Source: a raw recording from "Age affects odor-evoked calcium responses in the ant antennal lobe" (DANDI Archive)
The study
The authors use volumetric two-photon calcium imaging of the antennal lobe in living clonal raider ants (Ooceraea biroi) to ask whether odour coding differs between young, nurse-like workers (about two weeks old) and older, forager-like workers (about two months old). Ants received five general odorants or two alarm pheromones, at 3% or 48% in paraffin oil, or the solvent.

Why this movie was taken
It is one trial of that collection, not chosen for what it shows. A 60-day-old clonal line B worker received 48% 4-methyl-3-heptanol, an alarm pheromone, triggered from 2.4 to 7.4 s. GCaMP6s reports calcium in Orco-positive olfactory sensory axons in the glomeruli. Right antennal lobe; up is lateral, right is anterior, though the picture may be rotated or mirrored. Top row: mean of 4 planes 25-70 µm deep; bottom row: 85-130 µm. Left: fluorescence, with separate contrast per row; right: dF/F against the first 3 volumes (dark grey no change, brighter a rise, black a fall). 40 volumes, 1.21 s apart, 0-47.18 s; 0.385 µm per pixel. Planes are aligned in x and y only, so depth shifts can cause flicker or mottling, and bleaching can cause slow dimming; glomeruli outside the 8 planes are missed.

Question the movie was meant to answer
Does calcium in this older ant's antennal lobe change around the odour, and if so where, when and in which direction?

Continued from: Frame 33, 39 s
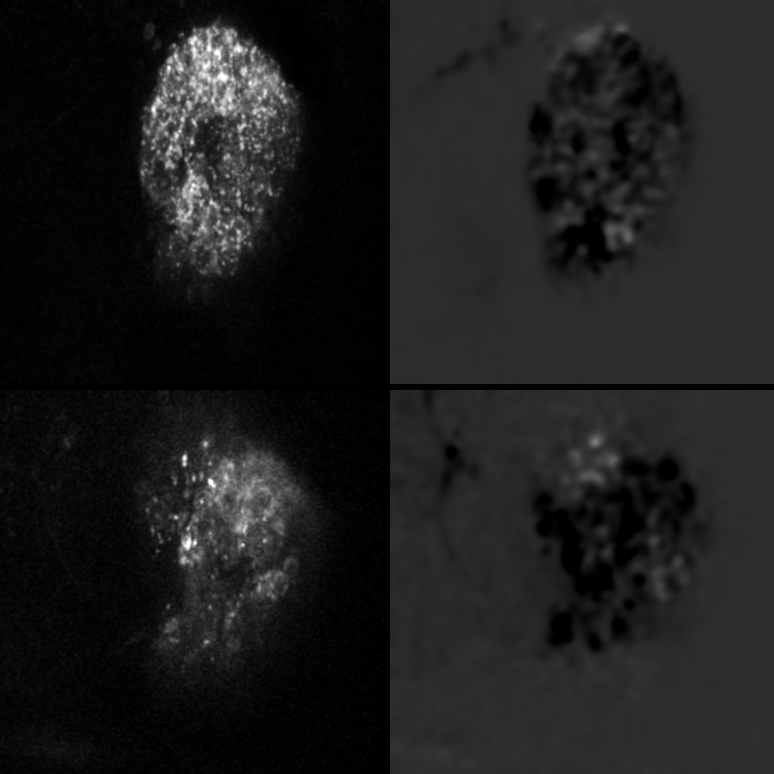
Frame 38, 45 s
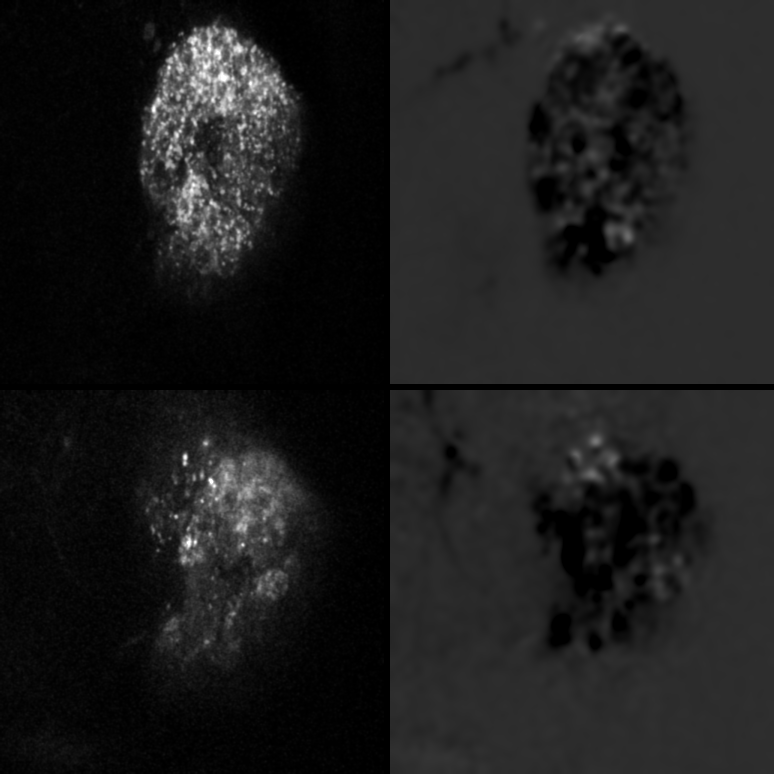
The sensory axons settle into a nearly steady state, with no new glomerulus activating up to about 37 s after odour offset. The brain has largely stopped swinging: the lateral axon puncta, bright posterior cluster and shallow dim core keep their places, and the GCaMP6s pattern varies only slightly between volumes. The shallow medial rise and fall and the small lateral rises in the deeper lobe persist, as expected if the lobe has come to rest offset from baseline. Steady rises could also reflect sustained calcium, but neither began clearly with the odour. The deeper falls remain widespread, averaging about 20% across the lobe and more in the bright posterior cluster, which slowly dims; bleaching may add to them.

At the anterior margin, the candidate fades until its patches average no more than their starting level, leaving only faint spots, although a rounded territory there looks at least as distinct as before. A slow decline in calcium is possible, but small residual movement or bleaching could do the same, so a pheromone response there remains unproven.

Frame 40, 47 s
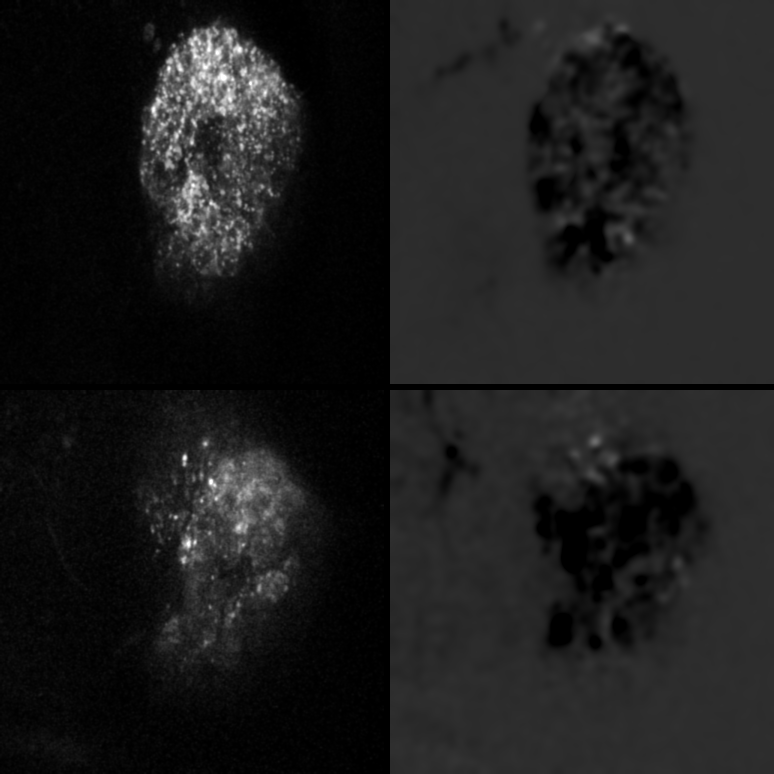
The sensory axons end the trial, about 40 s after odour offset, with no new glomerulus activating. The steady state I described at 45 s lasts only through 46 s. In the last volume, GCaMP6s falls deepen and merge across the deeper lobe, and the small lateral rises weaken. The shallower terminals keep their overall brightness but rearrange, with a darker core and a fainter medial rise. A thin process posterior to the deeper lobe comes back into view, so a modest depth shift is more likely than inhibition or bleaching, which would not bring back a structure.

At the anterior margin, the candidate again shrinks to faint spots at the outer edge, as in earlier displacements. Its first brightening during the odour leaves input to one or two glomeruli possible, and two other older workers given the same pheromone showed strong, lasting rises at a similar site. Here, though, its later course mostly follows brain position. This trial therefore shows no secure calcium response to 4-methyl-3-heptanol. It does not show that this older ant failed to respond, because movement could mask a weak signal and responsive glomeruli could lie outside the imaged planes.

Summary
Orco-positive sensory axons carry odour-driven spikes from the antenna to receptor-specific glomeruli, where GCaMP6s reports calcium in their terminals, not projection-neuron output. At rest (0-2 s), dense punctate terminals surround a dim core in the shallower lobe, while the deeper lobe holds rounded territories and a few persistently bright spots.

During the pheromone stimulus (2.4-7.4 s), no broad activation appeared. A patch at the deeper lobe's anterior margin brightened by about 14% at 4-6 s, broke up at 7 s and became a compact rise of about 40% at 10-11 s. From 7 s the brain probably shifted in depth repeatedly, notably at 7-8, 12, 16-18 and 22-24 s: lateral puncta faded and returned together with the signal, which inhibition alone would not explain. The anterior patch persisted but changed shape with these shifts. Slower drift followed at 29-33 s, a brief jerk at 36 s and near-steadiness until 46 s. By 45 s the patch had faded to its starting level. By 47 s the lobe was dimmer by about 23% in the deeper planes and 13% in the shallower ones, probably from displacement plus some bleaching.

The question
The movie answers only partly. It gives no sign of strong, widespread sensory activation by 4-methyl-3-heptanol in the imaged planes. The best candidate for a calcium rise is one or two glomeruli at the deeper lobe's anterior margin, starting at 4-6 s and clearest at 10-11 s.

For it: in two other older ants given the same dose, glomeruli at a similar anterior-margin site rose by about 60-100% from 6-7 s and stayed raised for much of the trial, in one of them as a similar pair of patches. Against it: its shape changes with the anatomy, lateral puncta brighten at the same moments, and in this ant's other trials roughly the same site rose by 25-30% at most, whether the odour was this pheromone or propionic acid. Propionic acid raised a different territory in this ant by more than 100%, so its axons could report a strong response. The candidate is plausible but unproven. The shallow medial rise looks tied to position. Falls dominate later (22-47 s), but they cannot be read as inhibition. A weak response, or one in unimaged glomeruli, remains possible.

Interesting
1. Large brain movements began near the end of the odour, recurred and then subsided. This pheromone makes freely moving workers unsettled (PMC9941220), so it may have aroused the ant, but the same ant's lobe also shifted with propionic acid, so gut or body movements may arise anyway. I am fairly sure of movement, but unsure of any link to odour. Filming the body during repeated pheromone and solvent trials would test this.

2. A posterior axon cluster and a central spot are bright before the odour, and both lose nearly 40% by the end, more than the lobe around them. They could have high resting calcium, dense axons or strong expression; the brightness is clear, its cause is not. A calcium-insensitive red marker in the same axons, with antennal nerve block, would separate these.

3. The deeper lobe's lateral side holds coarse, separate puncta, unlike the smoother territories beside them. They may be axon bundles entering the lobe or large varicosities of a distinct sensory group. This is a guess, since depth shifts change what is seen. Fine-step stacks, sparse axon labelling and presynaptic staining would distinguish bundles from terminals.

